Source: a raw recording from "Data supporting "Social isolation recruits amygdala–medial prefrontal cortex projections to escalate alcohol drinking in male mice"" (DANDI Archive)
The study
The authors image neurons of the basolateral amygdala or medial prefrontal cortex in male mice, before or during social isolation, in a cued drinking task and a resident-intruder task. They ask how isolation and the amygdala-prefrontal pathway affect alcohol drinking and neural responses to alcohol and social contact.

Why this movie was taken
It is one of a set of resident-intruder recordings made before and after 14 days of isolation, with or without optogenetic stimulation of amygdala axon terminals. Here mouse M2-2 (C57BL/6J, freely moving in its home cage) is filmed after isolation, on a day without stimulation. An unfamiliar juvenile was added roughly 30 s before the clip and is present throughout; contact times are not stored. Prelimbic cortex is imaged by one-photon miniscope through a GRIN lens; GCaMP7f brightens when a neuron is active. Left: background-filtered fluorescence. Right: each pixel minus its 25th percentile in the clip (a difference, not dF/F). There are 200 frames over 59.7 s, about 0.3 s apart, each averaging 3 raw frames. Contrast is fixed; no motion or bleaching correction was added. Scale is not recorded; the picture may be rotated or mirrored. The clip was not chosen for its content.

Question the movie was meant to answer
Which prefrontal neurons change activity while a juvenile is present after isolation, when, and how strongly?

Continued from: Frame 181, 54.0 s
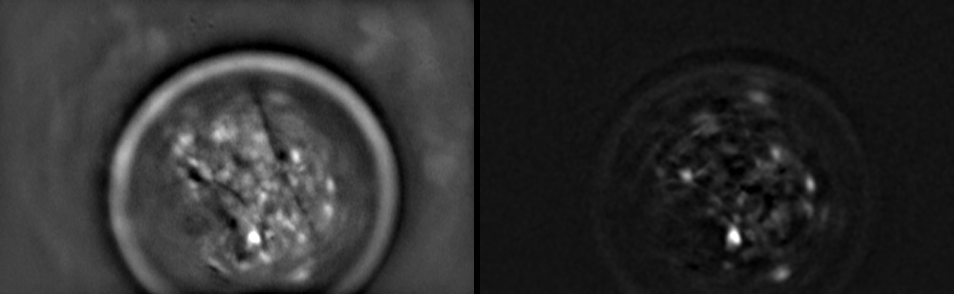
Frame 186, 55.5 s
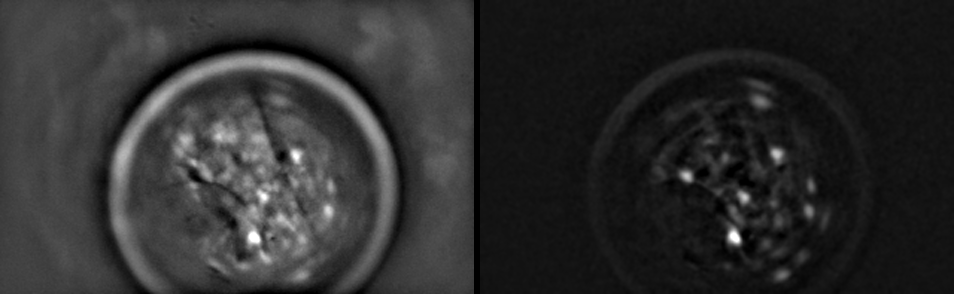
A group of neurons closer to the vessels rejoins almost together around the still-firing lower neuron. Between about 54.6 and 55.5 s the neuron beside the long vessel's lower end jumps to compact and bright, the source just below the old central one nearly triples, and the small soma between the vessels and one of the paired sources emerge. These four also rose together near 41 s, so a subset of that ensemble is probably being re-engaged, favouring shared input or local excitation over separate inputs. The quiet lower central neuron's site brightens at the same time. The rim shifts at 54.9 s, but the rises are larger than the tissue's small displacement explains.

The lower neuron stays bright, extending its bout. The lower soma by the branching vessel stops fading and strengthens slightly by 54.9 s, so it probably kept firing. Near the lens edge the second cell weakens from 54.9 s, suggesting another short burst, while the neuron that led at 37 s keeps climbing.

The patch above the branching vessel dissolves as the rim shifts, and the second band by the long vessel's upper end sharpens then, so both may be movement. Contact remains unknown.

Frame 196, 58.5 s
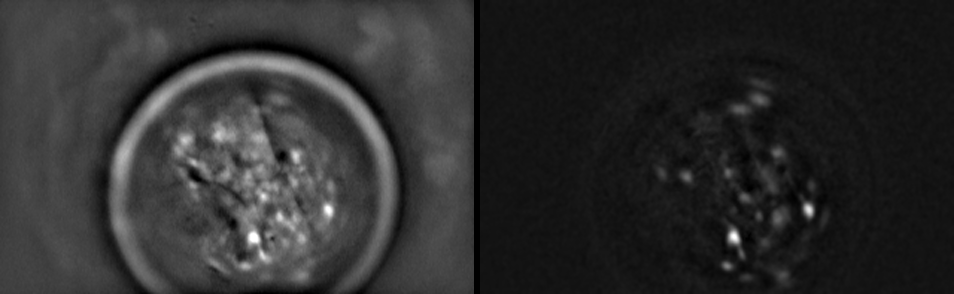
Activity narrows again as the neurons that rejoined at 55.5 s fall away and a cell across the long vessel takes over. The source just below the old central one and the neuron beside the long vessel's lower end dim together, halving in about three seconds. That is close to the 2.4 to 2.7 s taken after this clip's most abrupt bursts, so one brief burst followed by calcium clearance is enough to explain it. The lower soma by the branching vessel fades similarly, while the lower neuron stays intense and eases only near the end, extending its long bout.

Near the lens edge, the neuron that led at 37 s, already raised at 55.5 s, pauses and then climbs again from 57.0 s, becoming bright in both panels by 58.5 s, as expected for a building spike train. Its close neighbour fades meanwhile, favouring selective recruitment over a focus shift. A small cell beneath the lower neuron and a source beside the long vessel's upper end emerge by 57.6 s, suggesting modest new firing. The mottling clears by 56.4 s, so most of these changes occur in steadier tissue. The thin line along the long vessel near 57.9 s is probably a vessel-edge effect.

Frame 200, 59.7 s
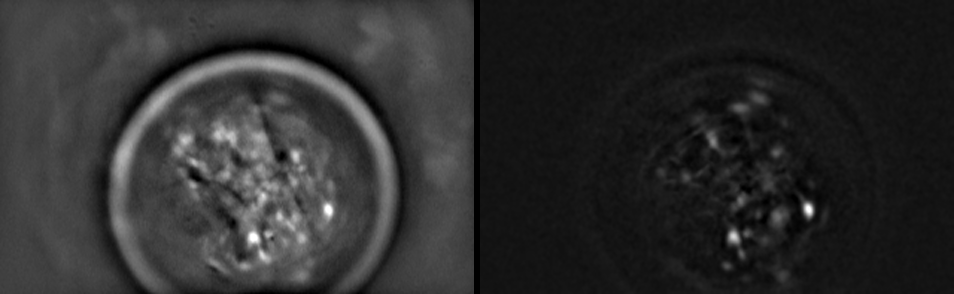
The neuron near the lens edge, across the long vessel, now leads the prelimbic field as the lower neuron's long bout winds down. The lens-edge cell is still brightening at the end in both panels, so it probably keeps firing; a thin process toward the long vessel stays visible in steady and mottled frames alike, which favours a dendrite. The lower neuron dims progressively but remains raised, as expected when its train thins and calcium clears. The lower soma by the branching vessel and a small source near the centre also fade, while a small soma below the lower central neuron's site, active in the first seconds, reappears by 59.1 s.

An elongated source above the branching vessel appears at 59.4 s and strengthens by 59.7 s, at the position of the upper soma that led at 16.8 s. It arrives with mottling and a rim shift, so it could be movement rather than a fresh burst. The sources at the long vessel's upper end persist.

The clip closes as it began, with sparse, changing membership rather than network-wide activation. Without contact times or a juvenile-free baseline, this turnover cannot be assigned to social contact or isolation.

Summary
Prelimbic neurons integrate amygdala, thalamic and hippocampal input. Firing lets in calcium, which brightens GCaMP7f. Through the minute, sparse groups took turns rather than the whole network rising.

Activity began in three main sources and a few weaker cells (0 s). A cell near the lens edge built up to 12 s, two somata near the branching vessel led at 15-18 s, and a lower central neuron fired two bouts (20.7 and 23.4-25 s). The central source dominated at 25.5-30 s, probably through sustained firing. Two neurons that had burst separately at 7.5 and 13.2 s switched on together at 32.4-33 s, and the lens-edge cell led again near 37 s. A broader ensemble, mostly of different cells, formed by 41.4 s and wound down by 46.8 s. Part of it returned together at 55 s. A second lower neuron fired from about 52 to 58 s, and the lens-edge cell led a third time at the end.

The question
Partly. The movie shows which sites change and when while the juvenile is present: the central source (0 and 24.5-33 s); a separate source just below it (41-47 and 55.5 s); two different pairs of branching-vessel somata (15-21 s; 38-46 s, the lower of these again at 49-55 s); two lower neurons (20.7-37 s; 40-47 and 52-59.7 s); an elongated neuron (13.2, 33.3 and 47.7 s); and the lens-edge cell (12, 36.6 and 57-59.7 s). Strength is only relative: the central source is strongest near 27.5 s, but the display saturates, the signal is a difference rather than dF/F, and movement distorts weak changes. The clip cannot show that the juvenile or isolation caused any of this, because contact times and a juvenile-free baseline are absent. One clip of the same mouse before isolation, also with a juvenile, shows a similar turnover (a median of 8 sites active at once, against 9 here), so sparse turnover by itself is not evidence of isolation; one clip per condition cannot test it.

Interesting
1. Two sites dark at 0 s, the lens-edge cell and the first lower neuron, later became leaders (12 and 20.7 s). These neurons may have begun unusually quiet, through inhibition or lack of drive. Confidence is moderate for the lens-edge cell, which stays dark until about 7 s, and lower for the other, because the bright central source nearby can create a dark surround. Test with motion-corrected, unfiltered traces beginning before juvenile entry.

2. Particular cells recur. The elongated neuron fired three bursts with nearly identical decays, the lens-edge cell had three slow rises, and the cells rising at 55 s overlap those of 41 s more than in any other stretch tested. This suggests re-engaged cells and at least one re-engaged group. Sparse prelimbic ensembles tuned to new or familiar mice are known among interneurons (PMC9432833), but cell type and contact are unknown here. I am fairly confident of the matching positions, but not that each is a single cell. Test with source extraction, shuffled event times and juvenile-free recordings, aligned to behaviour.

3. Several bouts lasted seconds, notably the central source and the late lower neuron. Recurrent excitation or lasting input could sustain them. Even abrupt bursts here take 2-3 s to halve, so only rises or plateaus, or clearly slower declines, argue for continued firing. Its cause is unknown. Test by deconvolution, electrophysiology, and silencing amygdala terminals or local excitatory cells.

